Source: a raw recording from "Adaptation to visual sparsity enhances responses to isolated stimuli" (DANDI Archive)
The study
The authors use two-photon imaging of genetically targeted neurons in the optic lobe of living, head-fixed female Drosophila viewing light and dark patterns. They ask how motion-vision neurons of the ON (brightening) and OFF (darkening) pathways adapt to stimulus sparsity, that is, whether contrast changes are rare and isolated or dense.

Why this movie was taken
It is one of many recordings across cell types, not chosen for what it shows, and may be uneventful. Mi1 neurons (ON-pathway medulla cells; genotype listed as +;UASGC6f;R19F01) express GCaMP6f, brighter with more calcium. One optical plane; fly 2-7 days old. Top: fluorescence. Bottom: difference from each pixel's median in the clip (grey none, white brighter, black dimmer). First minute of a 7 min recording, 0-59.69 s, 195 frames, each averaging 4 raw frames, about 0.31 s apart at the stated 13 frames/s (the file also carries a conflicting rate of 3). Stimuli and their times are not recorded; scale unknown; orientation may be rotated or mirrored. Background subtracted and smoothed; bleaching not corrected. Speckle is photon noise; whole-image jumps and paired black and white edges may be motion; faint stripes may be stray stimulus light.

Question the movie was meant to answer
Does calcium in Mi1 neurons change during visual stimulation, and where and when in the field?

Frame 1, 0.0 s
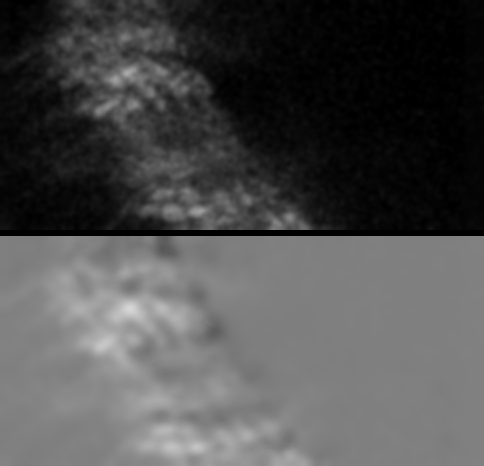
Mi1 neurons are columnar cells of the medulla, roughly one per point in visual space. Other work places Mi1 arbors in layers M1, M5 and M9/10, and shows that Mi1 calcium rises to light while its glutamatergic input L1 falls. The sign is inverted by glutamate-gated chloride channels, but Mi1 keeps responding when it alone loses them, so GABAergic inhibition through Rdl also contributes (PMC6845231). Mi1 terminals, probably cholinergic and excitatory, contact T4, the direction-selective ON cells (PMC5435463). GCaMP6f therefore reports brightening column by column, and the experiment asks whether this response scales with how sparse or crowded the contrast changes are.

Here the Mi1 arbors form an oblique band of neuropil with two brighter stretches and a dimmer one between. This could mean different layers, or simply columns that lie less well in focus, so I can't assign layers yet.

The arbors sit above their clip median, consistent with raised calcium across many columns at once, perhaps from light or the onset of scanning. However, dark margins along one flank suggest the tissue is displaced from its usual position, so a visual response can't yet be claimed.

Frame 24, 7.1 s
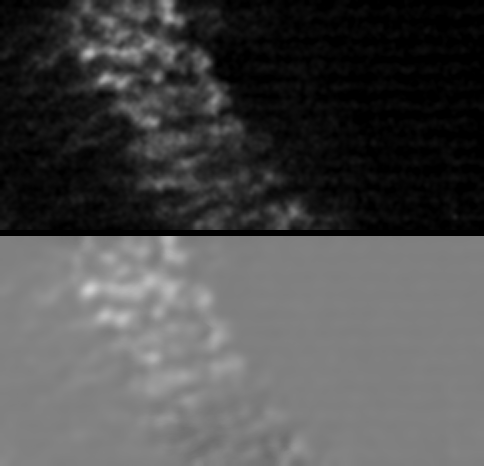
Mi1 columns go from a slow decline to a brief response shared by all of them, then to a clear low. Once the tissue settles, it shows a single ribbon of repeating transverse arbors, with thin neurites leaving one flank. It is probably one layer with neighbouring columns along its length, perhaps M9/10, where Mi1 ends.

Calcium is highest at 0.3 s and falls by almost half by 3.7 s, most slowly in the lower columns. This may be recovery from the onset of scanning light. Faint background stripes, absent until then, appear at 4.0 s, probably because the stimulus screen has started. At 4.3 s every column and the neurites brighten together, with no delay along the ribbon, and by 5.2 s calcium has dropped to about a quarter of that peak, below the clip median. A brief brightening followed by darkening would do this: release from inhibition, then its return.

The upper and middle arbors recover from about 5.8 s and are clearly raised at 7.1 s while the lowest columns remain low. These changes in stable arbors argue against bleaching or movement alone. Stimulus times are not recorded, so the link to the screen is inferred.

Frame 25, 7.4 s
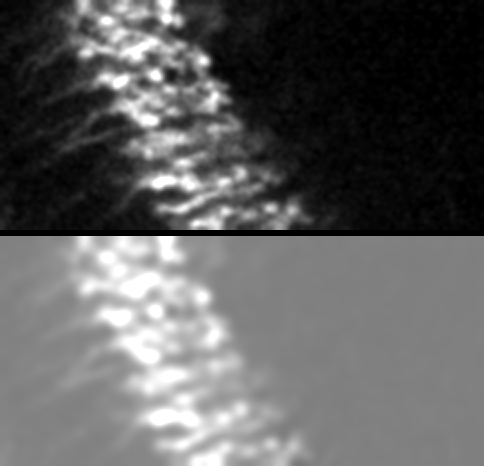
Mi1 neurons along the whole visible ribbon raise their calcium within one frame interval (about 0.3 s), to about 2.5 times the level just before. Upper arbors that had begun to brighten at 7.1 s are now much brighter, and the lower columns, dim a moment ago, have joined them. The cluster at the lowest edge, on the flank away from the neurites, has risen least. The arbors keep their positions and the cell-free background does not brighten, so movement or stray light cannot easily explain the rise. The thin neurites also brighten, so calcium probably rises there too.

Unlike the 4.3 s response, which had no leading group, this one begins in the upper columns and reaches the lowest edge last. Probably a brightening swept quickly across the part of visual space these columns view, releasing each from inhibition in turn, although one broad brightening with unequal gain remains possible. Background stripes vary from frame to frame and are too weak to show when the light changed. Amplitude also varies between arbors, perhaps from expression or focus.

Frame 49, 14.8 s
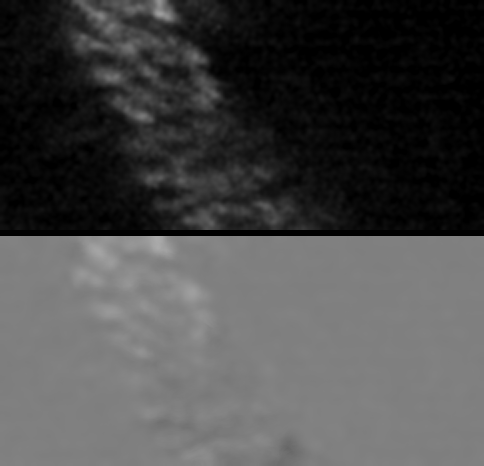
Mi1 neurons clear most of the calcium from the shared response within about a second, respond locally, and then give a second shared response almost as large as the first. At 7.7 s the lowest-edge cluster peaks while the upper arbors already fall, so the first response ended last at the lowest edge. A modest rise along the ribbon follows at 9.8–10.2 s, and the cluster stays active until about 11.7 s. The middle group brightens at 12.3 s while most arbors are lower.

At 12.9 s the lower columns rise steeply, to about three times their median, while the upper arbors have barely changed. By 13.2 s the whole ribbon and the neurites have joined, and calcium declines through 13.5 s to low levels at 14.8 s. The order is therefore reversed: lower columns led here, upper columns at 7.1–7.4 s. Probably a brightening crossed the same columns in the opposite direction. A response this large 5.8 s after the last argues against bleaching or response loss. Slight shifts or blur, as at 13.5 s, could alter individual arbors.

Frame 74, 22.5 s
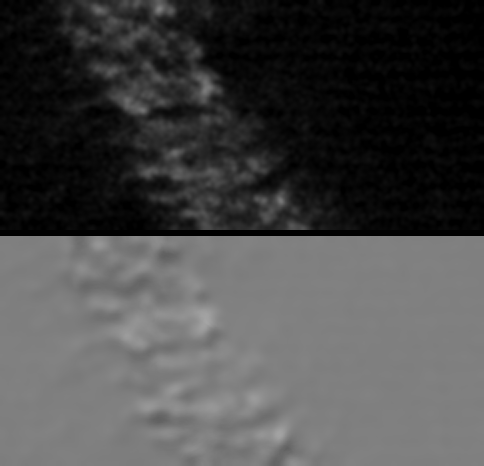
Mi1 columns go through local responses, then another strong shared one that starts in the upper columns, and clear most of the calcium within about a second. At 16.3–16.9 s the lower columns and lowest-edge cluster rise modestly. At 17.2 s one group midway along the ribbon brightens at both flanks together, which suggests varicosities of the same column or of close neighbours. This group remains raised at 18.5 s while the lowest columns fall below their median, so the activity is not global.

At 19.7 s the upper and middle arbors and the flanking neurites rise steeply while the lower columns rise less and the lowest-edge cluster hardly changes. At 20.0 s the lower columns and cluster reach their peak as the upper arbors begin to fall. This repeats the order of 7.4 s and reverses that of 13.2 s, as a brightening moving back and forth across visual space would do. Most of the calcium is gone by 21.2 s, although the middle group remains slightly raised.

At 22.5 s calcium is low overall; paired light and dark edges indicate a slight shift, so its local differences are unreliable.

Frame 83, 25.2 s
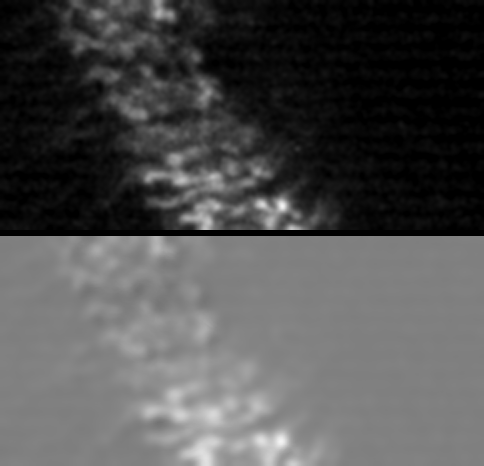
Mi1 calcium shifts from the upper and middle columns to the lowest ones, so different parts of the map are driven in turn. After a low point at 22.8 s, the upper and middle arbors rise slightly by 23.4 s, with a weaker rise lower down, and this is gone by 24.0 s. The middle group that responded at 17.2 s then rises again across both flanks at 24.3 s and stays raised at 24.6 s, while the lowest columns sit below their median.

By 25.2 s the lowest columns have the strongest signal, having risen within one frame interval, and the upper arbors are only modestly raised. Probably a brightening reached the lower columns' part of visual space first, as at 12.9 s. The dim zone between the middle and lower groups also doubles its signal. It looks weaker only because its resting signal is lower, from less indicator or fewer in-focus arbors.

Blurring and small shifts make the weaker 22.8–24.0 s fluctuations uncertain, but cannot easily explain the large rise in the lower columns.

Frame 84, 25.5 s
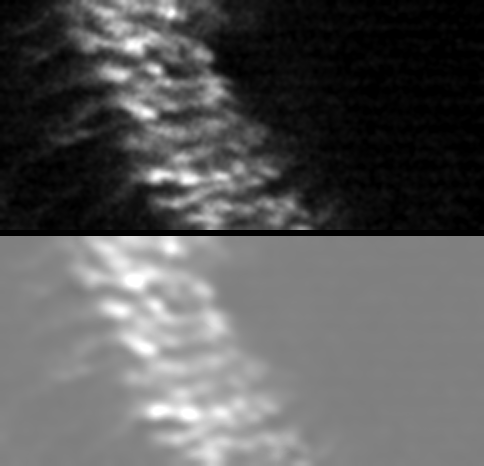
Mi1 columns in the upper and middle ribbon now raise their calcium sharply, about doubling within one frame interval. The lower rows are still gaining while the lowest-edge cluster is already falling. Calcium is high along nearly the whole ribbon, and the thin neurites on one flank brighten too. The zone between the groups rises in proportion with its neighbours, so it is driven as they are. Neighbouring columns are thus in different phases, with the lowest edge ahead.

Probably brightening reached the lowest columns' part of visual space first and the upper columns about 0.3 s later. The order matches that at 13.2 s and is opposite to 7.4 and 20.0 s, which favours a brightening sweeping alternately in two directions over unrelated patches.

The arbors also shift slightly sideways, so the loss of the lowest bright spots could partly be defocus. The broad rise is too large for that shift alone, and the cell-free background stays dark.

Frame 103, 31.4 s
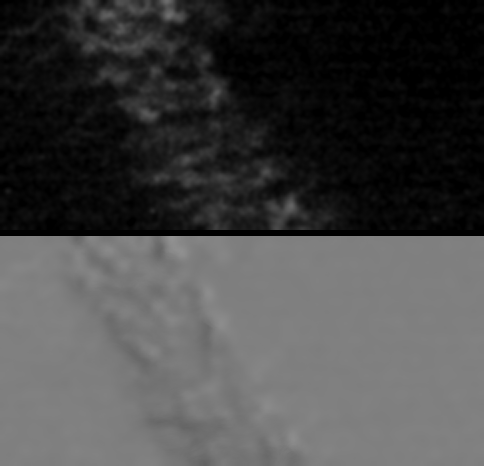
Mi1 columns clear the broad response from the lower end first and then return to local activity. At 25.8 s the upper arbors are still at their peak while the lower columns have lost much of their signal; by 26.5 s most arbors are near or below their median. The upper columns' late peak matches their late rise, so probably the brightening reached and left them last, after which calcium was pumped out.

Two local responses follow. At 28.9 s the middle group brightens at both flanks while the upper arbors lie below their median, as it did at 17.2 and 24.3 s. A small cluster at the lowest edge, on the flank away from the neurites, rises with it, peaks at 29.5 s and fades by 31.4 s. Probably one or a few columns in each place saw a bright patch. At 30.5 s the middle group drops below its median at both flanks while the arbors above hold theirs; this could be a dark patch restoring inhibition, or defocus.

Background stripes are strong at 29.5 s without a shared rise, so they do not mark broad brightening. At 31.4 s, paired edges mainly show displacement.

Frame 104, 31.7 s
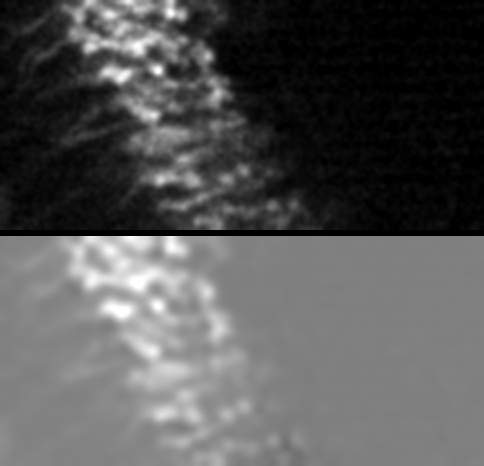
Mi1 columns along most of the ribbon raise their calcium within one frame interval, ending the quiet spell. The rise is strongest in the upper arbors, reaching about three times their median, and weaker lower down. The thin neurites on one flank also brighten clearly, so calcium probably rises there too. The small cluster at the lowest edge, on the opposite flank, has not joined and partly lies below its median. Slightly sharper focus alone cannot explain so large a rise.

Probably a brightening is again entering from the upper columns' side of visual space, as at 7.4 and 20.0 s, and has not yet reached the lowest edge. Shared responses near 7.4, 13.2, 20.0, 25.5 and now 31.7 s are about 6 s apart, and their leading end has alternated between upper and lower. One full back-and-forth therefore takes about 12 s. This strong response argues against lasting response loss.

The zone between the groups more than triples its signal, so it is driven like its neighbours.

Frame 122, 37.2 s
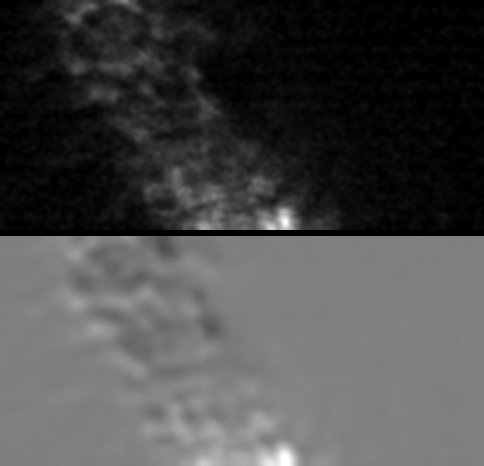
Mi1 columns complete the shared response at the lower end, clear it unevenly, and then activity narrows to the lowest columns. At 32.0 s the lower columns and the zone above them peak, and the lowest-edge cluster, silent at 31.7 s, becomes its brightest so far, while the upper arbors already fall. By 32.6 s the upper arbors have lost most of their signal while the lower group remains raised, and by 33.5 s nearly all are at or below their median. The lower columns therefore responded later, as expected if the brightening moved toward them.

At 34.8–35.1 s the lower transverse arbors and the cluster rise together while the upper and middle arbors stay low, and they fade by 36.0 s. At 36.3 s the middle group rises slightly. At 37.2 s the cluster brightens strongly, joined by weaker rises in nearby lower columns. Probably light reached these columns' part of visual space first. The arbors are displaced and blurred at 37.2 s, so focus may alter the cluster's size, and the upper arbors' paired edges are mainly movement.

The rhythm predicts another shared response about now, led this time by the lower columns.

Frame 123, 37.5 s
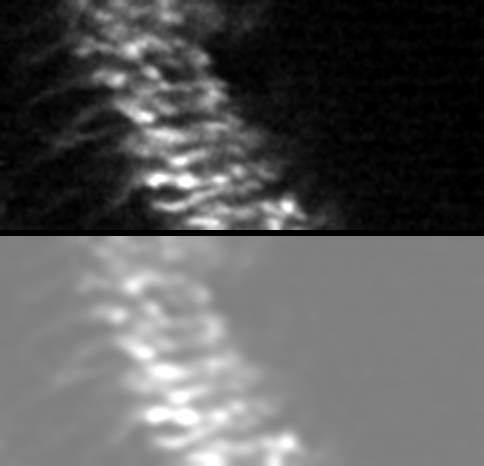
Mi1 columns along the whole visible ribbon raise their calcium within one frame interval, so the upper columns that were missing at 37.2 s now join the lowest ones. The rise is strongest in the middle and lower ribbon, especially varicosities on the neurite side, and the thin neurites brighten too. The cluster at the lowest edge, already bright, stays high. The zone between the groups reaches more than three times its median, as strong in proportion as any part.

Probably a brightening again relieved the columns' inhibition, 5.8 s after the last onset. The lowest columns lead, as at 13.2 and 25.5 s, whereas the upper arbors led at 7.4, 20.0 and 31.7 s. The order is not random but alternates, which strengthens the case for a brightening that crosses the map in one direction and then the other.

The tissue also returns to position, which may exaggerate individual arbors, but neighbouring arbors brighten without matching losses.

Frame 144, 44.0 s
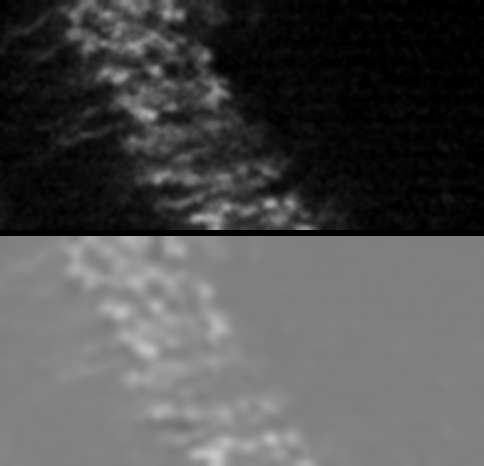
Mi1 columns finish the shared response at the upper end, clear it, and then respond locally before another broad rise. At 37.8 s the upper arbors peak while the lower columns already fall, and by 38.8 s most arbors are at or below their median. At 39.1–39.4 s the lower columns and the lowest-edge cluster brighten strongly across the ribbon's full width, with the neurite continuous with them, then return to baseline by 40.6 s. The lower transverse arbors brighten again at 42.2 s while the upper and middle arbors lie below their median. Probably bright patches reached the lower columns' part of visual space twice.

After a low point at 43.1 s, the middle group rises at 43.7 s, and at 44.0 s calcium is raised along the whole ribbon. The upper and middle arbors and the neurites are slightly ahead and the lowest edge least advanced. This comes 6.5 s after the 37.5 s rise, keeping the roughly 6 s rhythm and again starting away from the lowest edge. The smaller amplitude cannot be called adaptation, since the peak may fall between frames.

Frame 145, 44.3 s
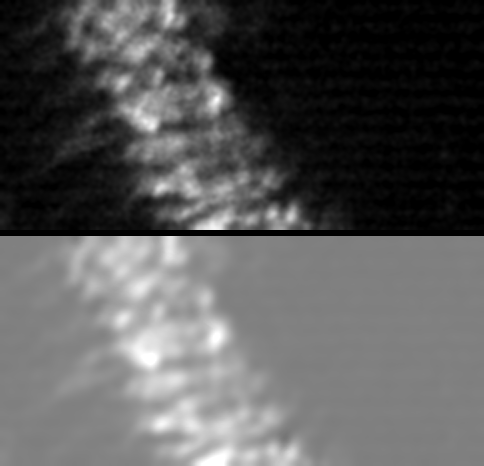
Mi1 columns keep gaining calcium along the whole visible ribbon, so 44.0 s caught the rising phase of this shared response and its smaller amplitude was not the peak. The middle group rises most, at both flanks together. The zone below it and the lower columns reach nearly as much in proportion to their resting signal, while the lowest-edge cluster is still behind.

Probably a brightening is crossing the map from the upper and middle columns toward the lowest edge, holding inhibition off while calcium entry outpaces extrusion. The rise spans at least two frames, where some earlier ones looked like one, perhaps only because of when the frames fell relative to its onset.

The tissue has shifted along the ribbon and smeared, so changes in single varicosities are unreliable. Blurring should dim fine arbors, though, so the overall rise is probably real calcium. Background stripes are faintly visible, but much weaker than the arbor signal.

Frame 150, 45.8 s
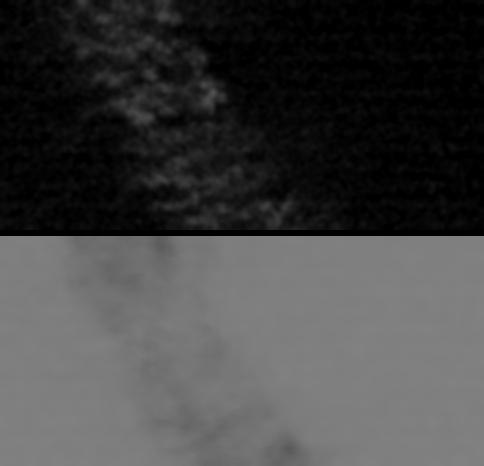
Mi1 columns clear the shared calcium rise along the whole ribbon, losing most of it within about 0.6 s and then settling more slowly. At 44.6 s the upper and middle arbors have dropped fastest, while the lower rows hold more signal and the lowest-edge cluster is still at its peak, so the response again ends last at the lowest edge. By 45.2 s nearly all columns, and the flanking neurites, are at or below their median, and they keep sinking to 45.8 s.

Probably inhibition returned as the brightening passed, closing Mi1's calcium entry and leaving pumps to extrude it; GCaMP6f's own decay adds to the tail. Arbors are blurred at 45.2 s but sharper at 45.8 s and still dim, so defocus cannot explain the loss. The small cluster at the lowest edge is furthest below its median, which may simply be its resting level between frequent local responses, or active inhibition by darkness.

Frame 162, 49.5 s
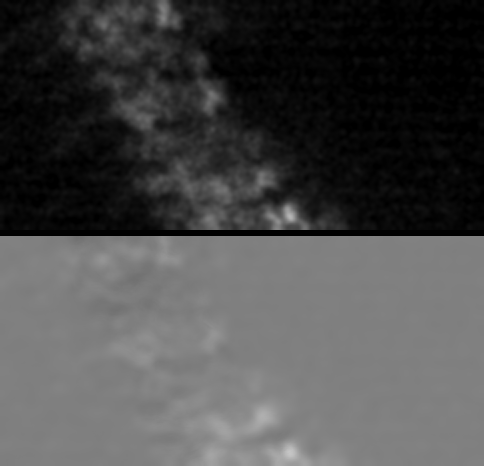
Mi1 columns move from their quietest spell so far into local responses in the lower, upper and middle parts of the map. At 47.1 s thin transverse arbors in the lower group brighten, mainly on the neurite side, while the upper arbors stay below their median. At 47.7 s the upper arbors rise as the lower rows fade, and by 48.3 s most columns are low again. At 48.6 s the middle group rises at both flanks together with the lower columns, now strongest away from the neurites, and both remain weakly active to 49.2 s.

Probably bright patches release different columns from inhibition in turn. The arbors are sharp at 48.6 s, so the change of flank within the lower group probably means that partly different columns or branches are active.

At 49.5 s the lower columns and the cluster at the lowest edge are clearly raised despite blur, and the upper and middle arbors only modestly. This comes 5.2 s after the 44.3 s peak, so it may be the start of the next shared response, led by the lower end.

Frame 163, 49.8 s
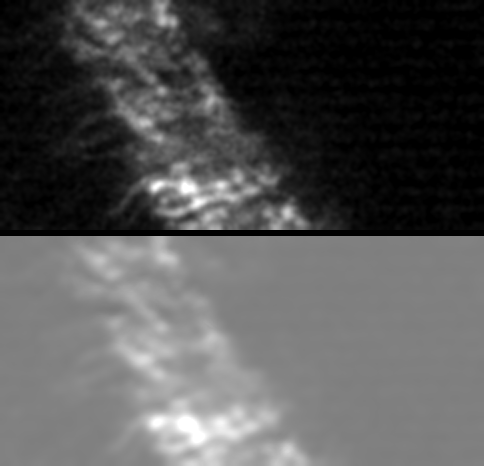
Mi1 columns along the whole visible ribbon raise their calcium within one frame interval, turning the lower-column activity of 49.5 s into another shared response. The lower group leads strongly, at more than three times its median: its transverse arbors brighten across the ribbon's full width, most in the varicosities on the neurite side. A thin neurite continuous with these arbors brightens as it leaves the flank, so calcium probably rises along the process too. The zone above them and the middle arbors follow, and the upper arbors have risen least in proportion, so the response grades smoothly from the lower end upward.

Probably a brightening is again sweeping from the lower toward the upper columns' part of visual space, about 5.5 s after the 44.3 s peak. This keeps both the roughly 6 s rhythm and the alternation, since the upper and middle arbors led at 44.0 s.

The lower arbors look crisper than at 49.5 s, which may exaggerate them, but the rise also fills the diffuse areas between arbors, so it is probably real calcium.

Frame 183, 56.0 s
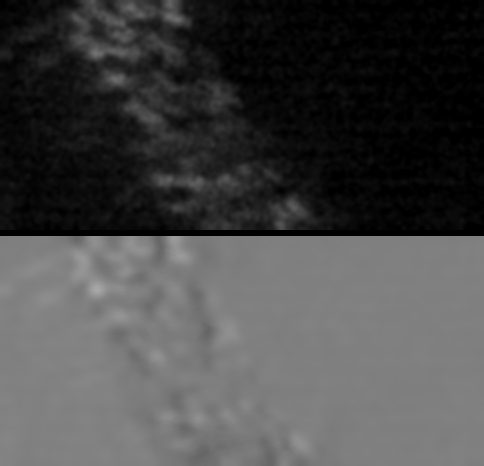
Mi1 columns complete the shared response at the upper end and return to local activity. At 50.2 s the upper arbors and the neurites reach their peak while the lower columns, strongest at 49.8 s, are already falling. By 50.8 s only the upper arbors are still raised, and by 52.0 s nearly all are well below their median. The upper columns were therefore driven later, as a brightening moving up the ribbon would do.

The lower transverse arbors and the lowest-edge cluster then brighten at 52.3–52.6 s, with the upper and middle arbors dark, and fade by 53.8 s. At 54.5 s the middle group alone rises at both flanks, as it did at 17.2 and 28.9 s. The lower columns brighten once more at 55.1–55.7 s. Probably bright patches reached these columns one after another. The tissue is displaced at 50.2, 52.6 and 55.1 s, but displacement should not favour one group so strongly.

At 56.0 s the lower columns have faded and the upper arbors and neurites begin to rise. This is 6.2 s after 49.8 s, so the rhythm predicts a shared response about now.

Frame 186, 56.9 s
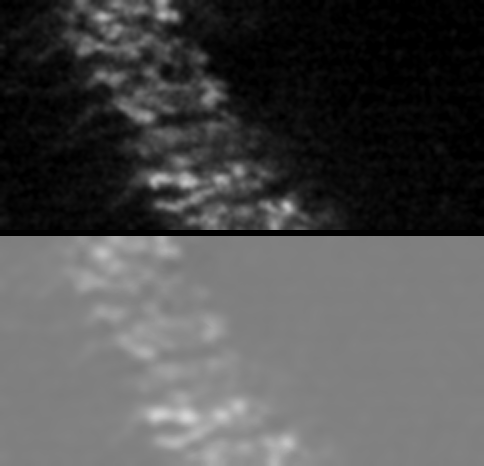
Mi1 columns along the whole visible ribbon raise their calcium together within one frame interval, then begin clearing it, so the shared response that the rhythm predicted at 56.0 s arrives at 56.3 s. It comes 6.5 s after the rise at 49.8 s, strengthening the case for a repeating stimulus. Upper, middle and lower arbors all join, including the zone between the groups, and so do the thin neurites on the flank.

Clearance is uneven. By 56.6 s the upper and middle arbors are already falling, while the lower transverse arbors stay high and the cluster at the lowest edge only now peaks. By 56.9 s all are lower, with the lower group still the most raised. Probably a broad brightening released all columns from L1's inhibition, with the lowest ones driven later or longer, as at 32.6 s.

Sharper focus exaggerates the rise, but the arbors remain sharp while they dim, so the fall is probably real calcium extrusion. A response this strong near the end of the clip again argues against lasting response loss.

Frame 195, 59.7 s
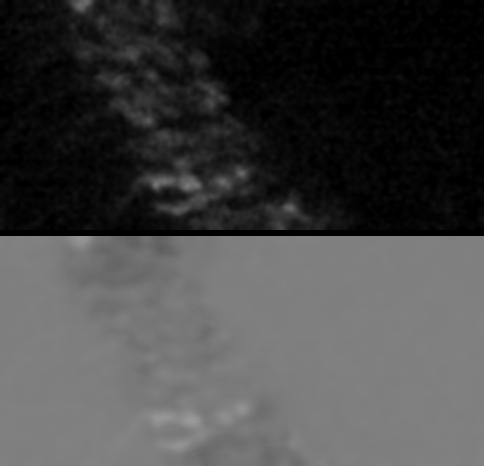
Mi1 columns clear the shared response along most of the ribbon, while one or two lower columns are driven again on their own. By 58.8 s the upper and middle arbors lie slightly below their median, yet the paired transverse arbors of the lower group, bright at 57.8 s and dimmer at 58.5 s, rise sharply again by 59.1 s and are fading at 59.7 s. The thin neurite continuous with them brightens in step, so calcium probably rises through the same cells' processes.

Position and focus barely differ between 58.8 and 59.1 s, making this among the clearest evidence for a local calcium response; the 57.2–57.8 s changes are less certain because blur and displacement intervene. Probably a small bright patch briefly relieved those columns of inhibition.

The lowest-edge cluster stays near or below its median at 59.1 s, so treating it as one unit with the lower rows was too coarse. Background stripes at 58.5–59.1 s accompany no shared rise, again separating them from broad brightening.

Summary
Mi1 neurons carry brightening signals column by column through the medulla to T4. In other work, light lowers L1's activity and Mi1's calcium rises; glutamate-gated chloride channels and GABAergic inhibition through Rdl both contribute to this inversion (PMC6845231). Here GCaMP6f reports repeated calcium transients in a ribbon of Mi1 arbors, probably neighbouring columns in one layer. Calcium declines from 0.3 s, then all columns respond together at 4.3 s, just after stimulus light seems to appear, and drop below their median by 5.2 s. Nine large shared responses follow, near 7.4, 13.2, 20.0, 25.5, 32.0, 37.5, 44.3, 50.0 and 56.3 s, about 6.1 s apart. Each rises within one to three frames and largely clears within about a second. They alternate in direction: the 1st, 3rd, 5th, 7th and 9th start in the upper columns, the others in the lower ones, mostly with 0.2–0.3 s between the ends (less at 7.4 and 56.3 s). Between them, smaller groups respond alone: the middle columns at 17.2, 24.3, 28.9 and 54.5 s, the lower columns at 34.8, 39.4, 42.2, 47.1, 52.6, 55.4 and 59.1 s, and the lowest-edge cluster at 29.5 s. Late peaks remain nearly as large as early ones, so there is no lasting response loss, but this says little about adaptation to sparsity.

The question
Largely yes for calcium, and by inference for vision. Mi1 calcium clearly changes in space and time, along the whole ribbon in the shared responses, with the flanking neurites, and locally in between. The 59.1 s response is especially convincing because position barely changes from 58.8 s. Faint background stripes, probably screen light, first appear at 4.0 s, one frame before all columns brighten. In an OFF-pathway Tm1 recording of the same dataset stripes begin at the same time, but calcium dips at 4.3 s and peaks at 4.6 s, the opposite order expected for a brief brightening then darkening. After 4.0 s stripe strength does not follow calcium, so it cannot time later stimuli. Without stimulus times the link remains inferred. Tissue displacement affects several frames, including 0.0, 37.2, 50.2, 52.6 and 57.8 s. Sparsity adaptation cannot be judged.

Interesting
1. The shared responses alternate in direction, so the pattern repeats about every 12.3 s. An ON edge sweeping back and forth across visual space would explain it. I am confident of the alternation, which held in all nine although weakly at 7.4 and 56.3 s, less so of its cause; the conflicting frame rate could rescale the times. Test with stimulus logs, darkness and single-column receptive-field mapping.

2. Whichever end is reached last also keeps its calcium longest: the lower columns after 32.0 and 56.3 s, the upper ones after 25.5 and 50.0 s. This argues that they are driven later, not that lower columns extrude calcium more slowly. Confidence is good. Compare decay after uniform flashes.

3. The level between responses falls by more than half from about 8–12 s to 45–49 s while peaks change little, so bleaching alone cannot explain it. It was as low at 5.2 s. Resting Mi1 calcium may rise when the stimulus begins and then settle, perhaps through luminance adaptation or behavioural state. Confidence is moderate, since focus also varies. Test with a calcium-insensitive red marker and body tracking.

